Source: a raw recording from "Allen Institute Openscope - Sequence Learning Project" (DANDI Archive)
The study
Head-fixed mice on a running wheel passively watch three 2 s natural movie clips (A, B, C: greyscale footage of mice and surroundings) while multi-plane two-photon imaging covers four visual cortical areas. Random-order sessions with grey screens come before and after training with fixed A-B-C. It asks whether cortical neurons come to predict a learned sequence.

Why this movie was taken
One of many routine recordings, not chosen for its content; random-order session, 3 earlier training sessions on record. Awake male mouse, 108 days, Cux2-CreERT2;Camk2a-tTA;Ai93(TITL-GCaMP6f); posteromedial visual cortex (PM), one plane 171 µm deep, 31 min into the session. GCaMP6f in upper-layer excitatory neurons brightens when a cell fires. Left: fluorescence, fixed contrast. Right: same field, dF/F against each pixel's clip median, 0% black to +46% white; steady brightness is therefore removed, and flickering speckle is noise. 142 frames, about 0.42 s apart (4 raw frames averaged), 0-59.26 s; 1.21 µm pixels; motion-corrected, smoothed. Onsets (s): A 2.8, 6.8, 8.8, 16.9, 20.9, 34.9, 50.9; B 14.8, 22.9, 42.9, 46.9, 52.9; C -1.2, 0.8, 10.8, 18.9, 24.9, 26.9, 30.9, 32.9, 40.9, 44.9, 54.9, 58.9; grey 4.8, 12.8, 28.9, 36.9, 38.9, 48.9, 56.9. Recorded running speed stays near 0.

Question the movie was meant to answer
Which cells change brightness, when, and is there any relation to particular clips or grey screens?

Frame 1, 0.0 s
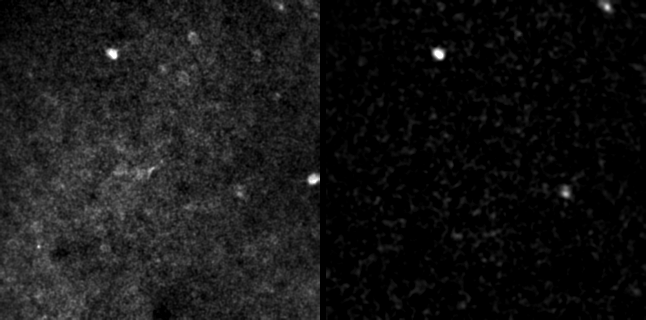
These are upper-layer excitatory neurons of mouse area PM, a higher visual area that receives input from primary visual cortex and combines it with local recurrent and feedback signals. When a neuron spikes, calcium enters through voltage-gated channels and binds GCaMP6f. The resulting fluorescence outlasts the spikes by several hundred milliseconds, so brightness reports recent firing. Faint ring-shaped somata fit an indicator excluded from the nucleus, the diffuse haze is probably neuropil, and the dark patches are probably vessel shadows. The experiment asks whether neurons prefer particular clips and, after A-B-C training, whether they carry expectations about what follows; random order breaks that sequence.

The mouse is still and about 1.2 s into clip C, with another C due at 0.8 s. Activity is sparse, as is typical of upper layers: one soma is strongly above its own median, a second, farther across the field, is moderately raised, and a third signal sits at the field's edge. Most other cells are at baseline. Another very bright edge cell shows no dF/F rise, so its brightness is near its usual level and does not by itself indicate a burst. With a single frame, the active cells could be responding to C, to earlier input, or firing spontaneously.

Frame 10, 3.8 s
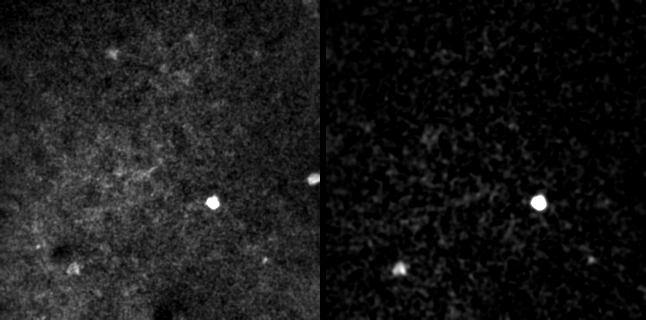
The active set of neurons turns over as the clips progress, a few cells at a time. The strongly active soma from the first C has fallen to a weak signal by 0.8 s, as GCaMP6f releases calcium once firing slows, and shows no comparable rise up to 3.8 s. The moderately active cell across the field rises again at 1.7 s, 0.9 s into the second C, and the signal at the field's edge returns by 2.1 s, 1.3 s in; both were raised 1.2 s into the first C. Another soma is weakly raised at 0.8 s, as the first C ends, then climbs from 2.1 s to a peak at 2.9 s, as the second ends. These three may follow particular moments of C, but two showings cannot exclude chance.

After A starts at 2.8 s, two previously quiet neurons are active by 3.4 s. One climbs steeply by 3.8 s, probably through continued spiking, while the other holds its level. They are candidate A responders; spontaneous firing or the switch away from C could also explain them.

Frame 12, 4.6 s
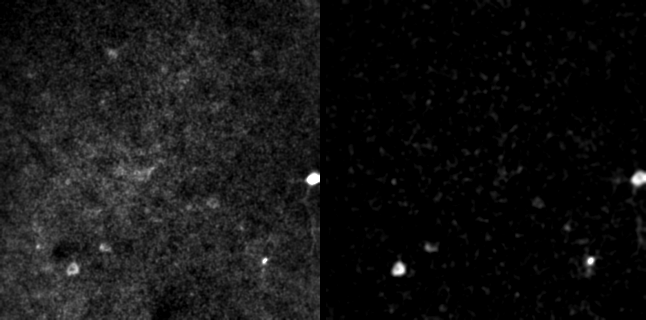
Neurons in PM take turns firing within clip A, which runs until 4.8 s, so the changes at 4.2 s cannot be a response to the grey screen. The steeply rising A candidate fades at 4.2 s and is almost back to baseline by 4.6 s, the decay expected of GCaMP6f once a short burst stops. The other candidate, which had held its level, brightens strongly at 4.2 s and has about halved by 4.6 s while still clearly active, so it is probably driven by a later part of the clip.

A small, compact structure flares at 4.2 s together with a thin process leading away from it. The process has nearly faded by 4.6 s while the compact part stays bright, perhaps because thin neurites clear calcium faster; it is probably a dendrite and the tip of a soma or a dendritic trunk. At 4.6 s the bright edge cell finally rises above its own baseline, with a faint process below it, and another soma near the vessel shadow is weakly raised. These last changes sit so close to the clip's end that the grey screen cannot be fully excluded for them. The repeat of A at 6.8 s will test whether this order is tied to the clip.

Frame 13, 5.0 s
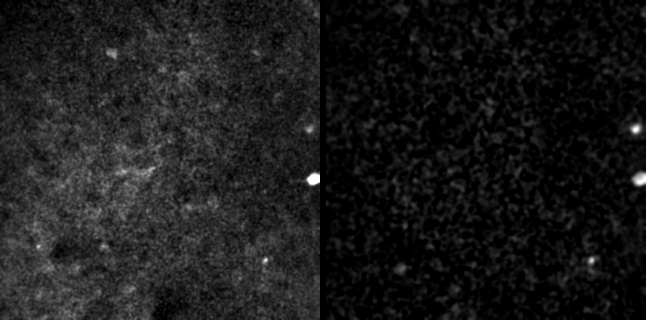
The neurons active late in clip A are quiet by the first grey frame, but their bursts were already ending. The late A candidate had about halved between 4.2 and 4.6 s and is barely above its median at 5.0 s. This looks like calcium clearing after a burst inside the clip rather than firing cut off by the grey screen at 4.8 s. The weakly raised soma by the vessel shadow has also disappeared. The compact structure dims but stays visible, while the bright edge cell holds its raised level, so it is either still firing or has not yet cleared its calcium.

A small spot near the same edge, quiet before, is now strongly raised. Its timing allows a response to clip offset, but also late A drive or chance; later grey onsets can separate these.

Some caution is needed: weak signal rises across the whole field, vessel shadows included, with no displacement of the tissue. The rise is therefore not specific to any structure and need not mean a neuropil response to grey.

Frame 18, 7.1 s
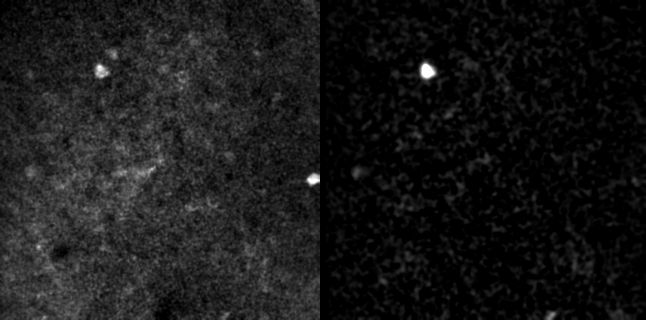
Grey does not silence these PM neurons. The compact structure and its process flare again at 5.5 s, 0.7 s into grey, far more strongly than at 5.0 s. The process has lost about two fifths of its signal by 5.9 s, when the compact part is still very bright, and both decay until about 6.7 s, repeating the order seen after 4.2 s. This supports one connected neurite, probably calcium entry from a new spike burst. Firing in both A and grey argues against simple A selectivity; a grey response or spontaneous firing remains possible. The edge spot and the bright edge cell fade over the same period, so neither sustains a response to grey.

A soma near the opposite edge is active at 6.7 s and mostly faded by 7.1 s, too early to be a clear response to A at 6.8 s.

Another soma then jumps from baseline to very bright at 7.1 s, about 0.3 s into A. This fits a fast visual response to the clip or to the end of grey, but one event cannot exclude chance. The late A candidate is still quiet, as expected this early.

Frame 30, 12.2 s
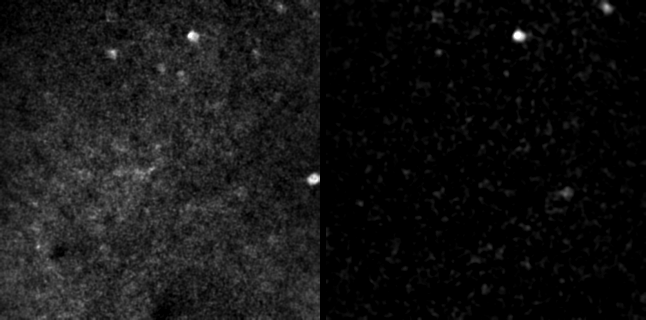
Two PM neurons now repeat with clip A, the strongest evidence so far for stimulus-locked firing. Quiet at 7.1 s, the early cell peaks at 7.6 s, 0.8 s into A, and fades at 8.0 s while the cell nearer the dark vessel shadow climbs to its peak at 8.4 s. In the next A, from 8.8 s, the early cell is up at 9.7 s, and the other peaks at 10.1 s and alone remains at 10.5 s. They lie exactly where the early and late candidates of the first A did, so they are the same neurons. Visual content at particular moments is the simplest explanation; immediate repetition shows nothing about learned order.

Both are quiet by 11.3 s, after C starts at 10.8 s, as other neurons take over. The soma active then, a close neighbour of the 7.1 s responder, is the one that was strongly active in the first C; it is nearly back to baseline by 12.2 s. At 12.2 s, 1.4 s into C, the soma that rose late in both earlier Cs is very bright, the edge signal is raised again and the moderately active cell of those Cs is faintly up. This third showing makes C drive likelier than chance for these cells.

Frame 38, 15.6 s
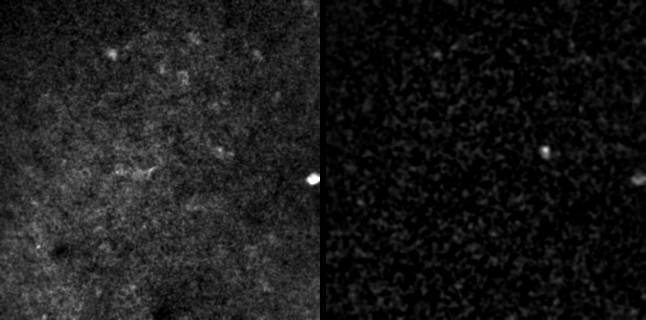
The PM population goes almost silent as clip C gives way to grey at 12.8 s, which fits firing driven by the movie. The very bright late-C soma is still strong at 13.0 s, 0.2 s into grey, then falls to barely above its median by 13.4 s, while the edge signal has already faded by 12.6 s. At 13.9 s no cell stands out. The compact structure's flare in the first grey period has no counterpart here, which weakens the idea that it responds to grey itself.

The bright edge cell then rises weakly at 14.3 s, is very bright at 14.7 s and already dimming at 15.1 s. Its rise starts before B at 14.8 s, so B cannot have triggered it; spontaneous firing is likely, and one event is no evidence of anticipation. A small compact source, probably a soma, appears at 15.1 s, 0.3 s into B, and brightens by 15.6 s as the edge cell fades further. It is a candidate B-onset responder, to be tested at 22.9 s.

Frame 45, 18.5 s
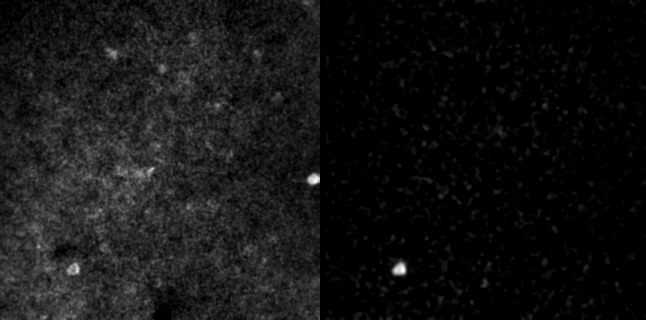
Clip A, after B this time, again engages the same early-late pair of PM neurons. At 17.7 s, 0.8 s into A, the early soma is modestly raised and the cell beside the vessel shadow only weakly. At 18.1 s the early soma is quiet and the other strong, and by 18.5 s it alone remains. Since A has now followed C, grey, A and B, the clip's content explains this timing better than any particular predecessor. A third soma, brighter than the early cell at 17.7 s and still up at 18.1 s, is the one active during C at 0.0 and 11.3 s, so it is not confined to one clip.

Clip B drew different activity. The B-onset candidate fades by 16.0 s, as a scatter of small spots and short process-like fragments lights up nearby, persists at 16.4 s and is largely gone by 16.8 s. Their shared timing, in tissue that does not shift, suggests neurites of one or a few neurons crossing the plane. The compact structure flares at 16.4 s too. At 16.8 s a corner soma flares and a faint branching process appears across the field, too early for A, so late B drive or spontaneous firing is likelier.

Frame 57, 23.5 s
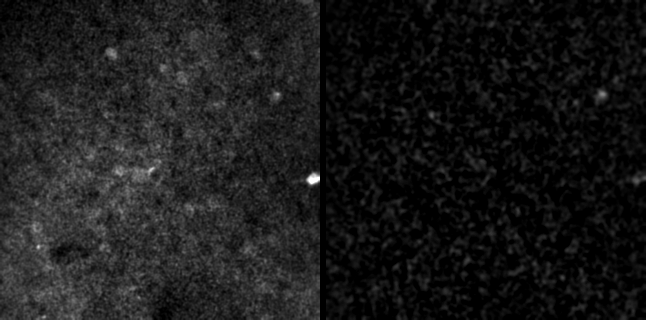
Clip A engages the same pair of PM neurons for a fifth time, now after C. The early A cell is only modestly raised at 21.4 and 21.9 s, 0.5-1.0 s into A. The cell beside the vessel shadow is just up at 21.9 s, bursts to extremely bright at 22.3 s, 1.4 s into A, and has mostly faded by 22.7 s. The order survives while amplitude varies separately in the two cells. A weak early response beside a strong late one fits trial-to-trial variation in spike number better than an adaptation shared by both.

During C, the soma already active in C at 11.3 s jumps from baseline to very bright by 19.3 s, 0.4 s in, and is mostly faded by 20.2 s, a short burst. Its weak return at 21.9 s, during A, argues against strict C selectivity. A small edge source is raised at 19.3 s, as it was 0.5 s into C at 1.3 s. The late-C soma is up again at 20.6-21.0 s, 1.7-2.1 s after C onset, dimmer than before but in its fourth C of four.

At 23.5 s, 0.6 s into B, one soma and the bright edge cell are weakly raised. This is too little to establish a B response.

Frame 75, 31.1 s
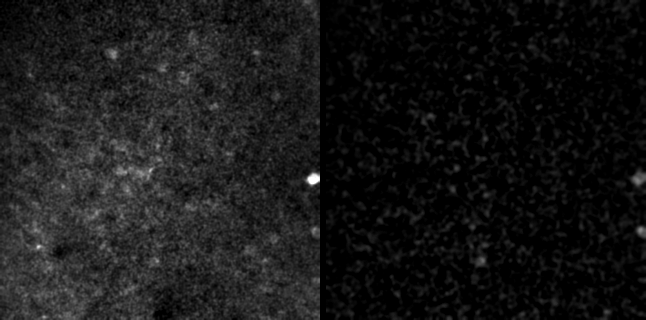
Clip B again recruits PM structures in order. At 24.0-24.4 s, 1.1-1.5 s into B, the spots and fragments of the first B light up at the same positions, so B content probably drives these neurites. The soma weakly raised at 23.5 s bursts among them at 24.0 s. At 24.8 s, 1.9 s into B, the corner soma is extremely bright and the branching process is active across the field, as at 16.8 s. That makes late-B drive likelier than chance. The branching shape fits calcium in a dendrite crossing the plane, though its link to any soma is unclear.

The population is nearly silent at 26.1 s, 1.2 s into C. The late-C soma then fires in both Cs: it is very bright at 26.9 s, 2.0 s after the first began, falls near its median by 27.7 s and climbs to a second peak at 29.0 s. It stays modestly raised 0.9 s into grey and is quiet by 31.1 s. It has now risen at the end of all six Cs. Another soma, often active in C, is briefly raised at 27.3 s.

At 31.1 s, 0.2 s into C, two edge cells and another soma are raised. The smaller edge source was also up early in C at 1.3 and 19.3 s, so C may drive it; the soma was already raised in grey, at 30.7 s.

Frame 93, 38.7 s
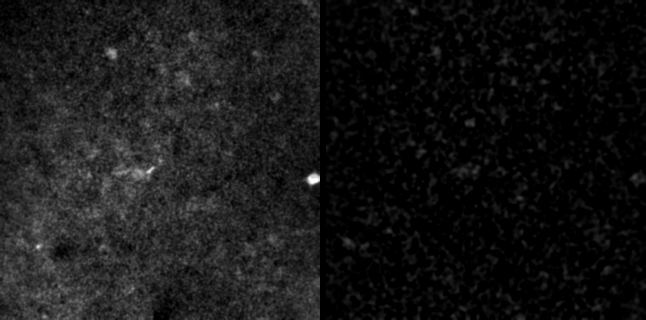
Clip A drives its pair of PM neurons a sixth time. The early A cell is extremely bright at 35.7 s, 0.8 s into A, and the cell beside the vessel shadow at 36.1 s as the early one declines. Both are near baseline by 37.0 s, when grey begins. The early cell's strong response after its weak fifth one argues against steady adaptation and fits trial-to-trial variation in spike number. The 7.1 s responder is moderately raised at 35.3 s, 0.4 s into this A, which followed C, so it does not need a preceding grey.

The two C clips before it recruit their usual cells. At 31.9 s, 1.0 s into the first, the moderately active cell and edge signal of earlier Cs are up again. The late-C soma rises at 32.8 s, 1.9 s in, falls near its median by 33.6 s, and is intensely bright at 34.9 s as the second C ends, with a thin process that is probably its dendrite. Eight Cs of eight have now ended this way, so C drive is much likelier than spontaneous firing.

In grey, an irregular central patch around a process is raised at 37.4 s and gone by 37.8 s. It is probably neurite calcium; one event does not establish a grey response.

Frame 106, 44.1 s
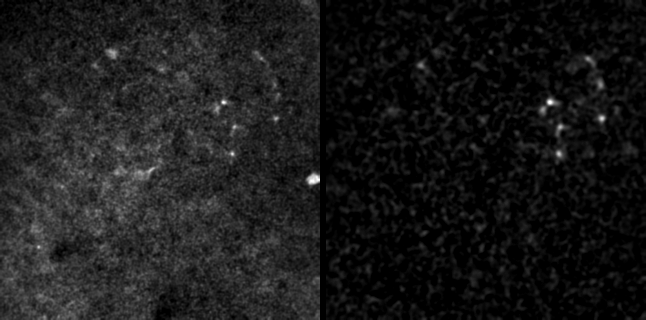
Area PM again shows scattered neurite activity midway through clip B. At 44.1 s, 1.2 s into B, small bright spots and short process-like fragments appear together, absent at 43.7 s. They occupy the same positions as in both earlier Bs, 1.1-1.6 s after onset, while the rest of the tissue stays in place. They are therefore probably the same neurites, driven by this part of B, in dendrites or axons of one or a few neurons whose somata are not identified.

Grey again fails to silence the area. Quiet at 39.5 s, the late-C soma is intensely bright by 40.3 s, 1.4 s into grey, along with the compact spot and its faint process. C cannot have triggered this, so the cell also fires outside its usual moment, probably spontaneously. It falls near its median during C, then rises from 42.5 s to a peak at 42.9 s as C ends, its ninth late-C rise in nine.

The soma active early in C at 19.3 and 27.3 s is modestly raised 0.3 s into C, very bright from 0.7 to 1.6 s and fading early in B. The usual mid-C cell and edge signal are raised at 42.0 s, 1.1 s in, so C engages several cells in succession.

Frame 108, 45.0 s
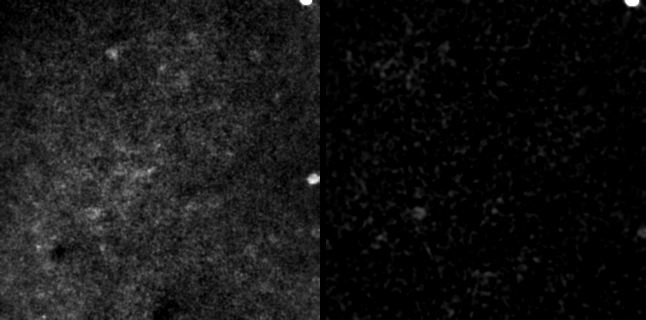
Late clip B recruits a corner soma in PM for the third time, which makes stimulus-locked drive considerably more likely than chance. The soma starts to brighten by 44.6 s, 1.7 s into B, and is extremely bright at 45.0 s. C has been on for only about 0.1 s by then, so the burst began in B and its GCaMP6f signal carries over the change. The position and the 1.7-2.0 s timing fit the cell active in the two earlier Bs, which came before A and before C, so B's late content explains the firing more simply than what follows it. The branching process across the field is faintly up at 44.6 s, again together with this soma.

The scattered neurites dim together by 44.6 s and are gone by 45.0 s, repeating the earlier order of neurites first, then corner soma. Their shared decay, with no movement of the tissue, fits calcium clearing after a brief burst. One ring-shaped soma is weakly raised at 45.0 s, too early to be attributed to C. B at 46.9 s offers the next test.

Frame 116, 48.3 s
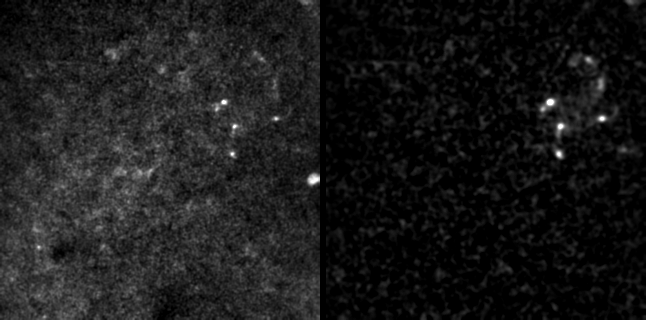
Midway through clip B, PM again shows clustered neurite activity, for the fourth time in four Bs, so B content very probably drives it. Faint spots appear by 47.9 s, 1.0 s into B, and by 48.3 s several are intensely bright beside short curved segments. This matches the 1.1-1.6 s timing and the positions seen in earlier Bs. Compact spots rising together probably mark dendrites of one neuron, or a few, cut where they cross the plane. Their return at fixed places, in tissue that does not shift, makes a focus change an unlikely cause. The corner soma is faintly raised at 48.3 s, too weak to confirm its late-B burst.

During the preceding C, that corner soma decayed while the soma often active early in C rose briefly at 45.4 s, 0.5 s in. The late-C soma climbed from 46.2 s, 1.3 s into C, and stayed very bright at 47.1 s before fading by 47.9 s. Its firing therefore began in C, not with B, and it has now risen late in ten Cs of ten, the most repeated response to any clip so far.

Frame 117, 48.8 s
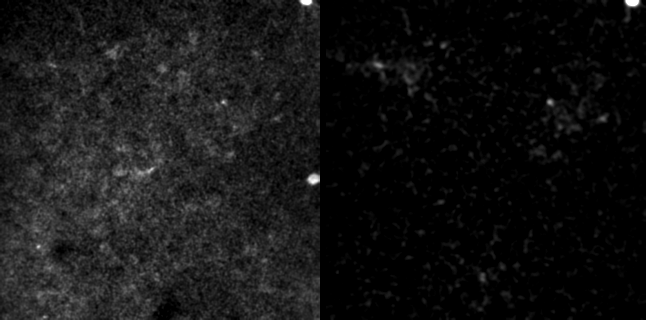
The corner soma in PM has now fired late in all four B clips. Faintly raised at 48.3 s, it is extremely bright at 48.8 s, 1.9 s into B. The rise began before grey at 48.9 s, so clip offset did not trigger it. The four Bs were followed by A, C, C and now grey, so late B content explains the firing better than a prediction of any particular next clip.

The neurite cluster, also present in all four Bs, collapses as the soma rises: one spot stays moderately raised, another weakly, and the rest are nearly gone. The spots probably report a brief burst whose calcium clears quickly from thin processes. Their opposite timing suggests that the cluster and corner soma follow different moments of B.

Across the field, the weak elongated patch is the branching process seen at the same point of the earlier Bs, in the same place. It again accompanies the corner soma, so late B probably drives this dendrite too, although nothing visible connects the two.

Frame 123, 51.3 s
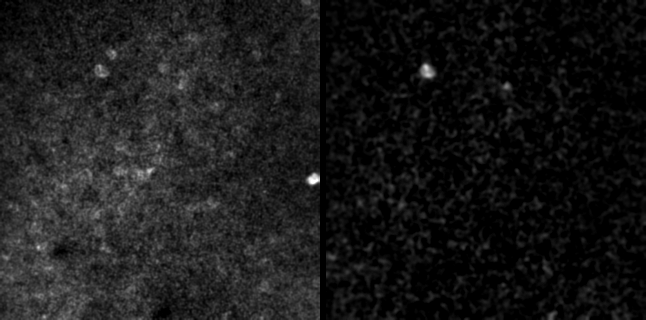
The PM population falls almost silent in grey, then one neuron fires soon after clip A begins. The corner soma is still very bright at 49.2 s, 0.3 s into grey, clearly raised at 49.6 s and down to a trace at 50.0 s. This decay fits GCaMP6f releasing calcium after the late-B burst, without renewed firing in grey. The neurite cluster and the branching process have largely gone by 49.2 s. Two small sources rise weakly at 50.0 s and vanish by 50.4 s, too little to suggest a grey response.

At 51.3 s, 0.4 s into A, a soma that was near baseline at 50.9 s is strongly raised, with its indicator-filled cytoplasm ringing a darker nucleus. Another small source is weakly up. The soma is the 7.1 s responder, at the same place and the same moment of A. It was also moderately raised 0.4 s into the A at 34.9 s, which followed C, so early A content explains it better than a grey-to-A transition. It has not risen clearly in every A, so its response is variable. It is still early for the usual A pair.

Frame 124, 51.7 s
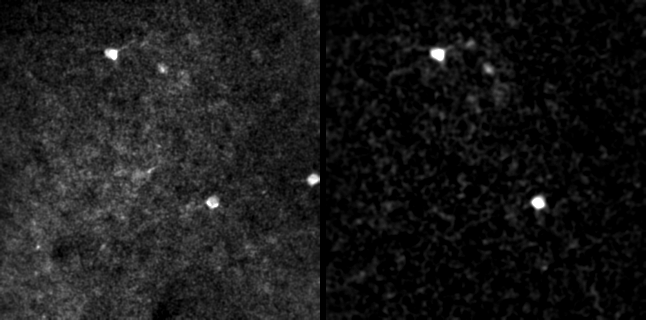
Clip A again passes firing from cell to cell in PM, within 0.4 s. At 51.7 s, 0.8 s into A, two somata well apart have jumped from baseline to far above their medians. This fits spike bursts beginning since 51.3 s. One is the early A cell, at its usual place and its usual moment, now strongly active in a seventh A. The other has thin processes extending from it, probably dendrites carrying the same calcium signal; it is the soma often active during C, seen before in A at 17.7 s. The later cell of the A pair, beside the vessel shadow, is not yet up, as expected.

The soma raised at 51.3 s is already nearly back at baseline, so its burst was brief. The bright soma with processes is its close neighbour, a different cell. The 7.1 s responder, the early A cell and then the cell beside the vessel shadow may mark successive moments of the same clip, if the last follows as before.

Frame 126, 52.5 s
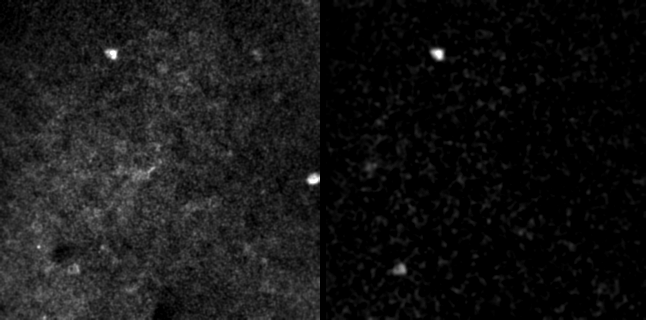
Clip A brings back its late PM neuron for a seventh time. The cell beside the vessel shadow is clearly raised by 52.1 s, 1.2 s into A, with its cytoplasm ringing a darker nucleus, and is dimmer but still active at 52.5 s. Its response is weaker than at 36.1 s, probably because it fired fewer spikes, yet its timing again holds.

The early A cell, which burst at 51.7 s, has dropped to a weak signal by 52.1 s and is gone by 52.5 s, just as the late cell takes over. This handover completes the pair's order in all seven As. The soma with thin processes stays intensely bright at 52.1 s and only then declines, so it probably fired for longer. Its processes dim sooner, consistent with faster calcium clearance from thin neurites. A is unlikely to be its specific drive, since it has fired in some As and in many Cs.

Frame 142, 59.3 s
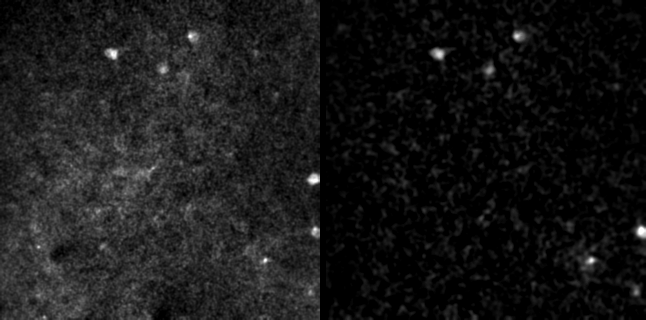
All three clips show locked firing in this last stretch of PM activity. The corner soma fires late in a fifth B out of five, extremely bright at 54.6 s, 1.7 s into B, and nearly faded at 55.9 s, during C. The branching process joins it as in the earlier Bs, so that dendrite is probably also driven by late B. The mid-B neurite cluster leaves only a faint trace at 54.2 s, 1.3 s in, its weakest showing.

The late-C soma rises from 56.3 s and peaks at 56.7 s, 1.8 s into C, its eleventh late-C rise in eleven. The mid-C cell and edge signal are up by 55.9 s, 1.0 s in, and the smaller edge source at 55.1-55.5 s and again 0.4 s into the final C, so C too engages cells in sequence.

The soma with thin processes is not A-selective. It brightens again in B, is near its median by 54.6 s, fires hardest during C, remains strong 0.3 s into grey and rises again by 59.3 s.

At 58.0 s, 1.1 s into grey, the compact structure and its process flare; by 59.3 s the process is nearly gone and the spot dimmer. Flares in A, B and some greys suggest irregular spontaneous firing. The late-C soma is also up at 59.3 s, too early for its usual moment.

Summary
Upper-layer excitatory neurons in PM receive visual input and local and feedback signals. Spikes admit calcium, GCaMP6f brightens, and the signal fades over roughly a second. Activity was sparse throughout: a few cells fired brief bursts, and many did so at fixed moments of a clip. Quiet cells may still have spiked, since single spikes are often missed with this indicator in such mice (PMC8060029).

In clip A, one soma sometimes fired about 0.4 s in (7.1, 35.3, 51.3 s), an early soma at about 0.5-1 s, then the cell beside the vessel shadow at 1.2-1.6 s. In B, a neurite cluster lit up at 1.1-1.6 s, then a corner soma and a branching process at 1.7-2.1 s. In C, a small edge source often rose at 0.2-0.5 s, two other cells at about 1.0-1.4 s, and one soma at 1.3-2.1 s. Grey often left the field nearly silent (13.9 s), but single cells and neurites still flared, as at 5.5, 40.3 and 58.0 s. With the mouse still, changes in running speed are unlikely to explain these patterns.

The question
The movie largely answers this. The A pair fires in order in all seven As and shows no comparable burst elsewhere. The corner soma fires late in all five Bs (16.8, 24.8, 45.0, 48.8, 54.6 s), with only a weak rise once in A (35.7 s). One soma rises at the end of all eleven Cs followed to their end (for example 2.9, 12.2, 26.9, 29.0, 34.9, 42.9, 46.7, 56.7 s), weakly in two, but also fires once in mid-grey (40.3 s) and early in the last C, after grey (59.3 s). The two mid-C cells each rise in about seven of eleven Cs. These links hold after different predecessors, so clip content is the simplest explanation. Another soma, with thin processes, prefers C but also fires in A and B.

No cell responds reliably to grey. In the same field a day later, in another random order, the A pair, the mid-B cluster, the corner soma and the late-C soma keep their clips and timing; they mostly do so six days earlier too, during the first training session on record. This favours sensory drive over a product of the later training, but one minute of random order cannot reveal learned prediction.

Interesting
1. B recruits dendrites or axons at particular moments. The cluster appears at the same positions at 16.0, 24.4, 44.1 and 48.3 s, with a trace at 54.2 s; the branching process accompanies the corner soma in all five Bs. The tissue does not shift, so focus is an unlikely cause. This could reflect spikes spreading back from somata out of the plane, or local dendritic input; in V1 layer 5 neurons, dendritic and somatic signals are highly coupled (PMC6974354). Confidence is good on the repetition, low on the mechanism. Volumetric imaging with sparse labelling could trace the parent cells.

2. Timing is steadier than amplitude. The early A cell peaks at about 17% above its median in the fifth A and over 80% in the first and sixth, while the late A cell is strong in the fifth (22.3 s) and weaker in the seventh (52.1 s). Because the two vary separately, a single brain-state gain is not enough. In V1, episodes of firing to movies likewise keep their timing while their gain changes across weeks (PMC8397750). Many repeats with pupil tracking would test the cause.

3. A compact structure and its process flare in grey at 5.5 and 58.0 s, but also in A at 4.2 s and B at 16.4 s; the spot also flares in grey at 40.3 s. This suggests internally generated firing, with a delayed offset response less likely. Confidence is low. Long grey periods and many clip offsets would separate these.

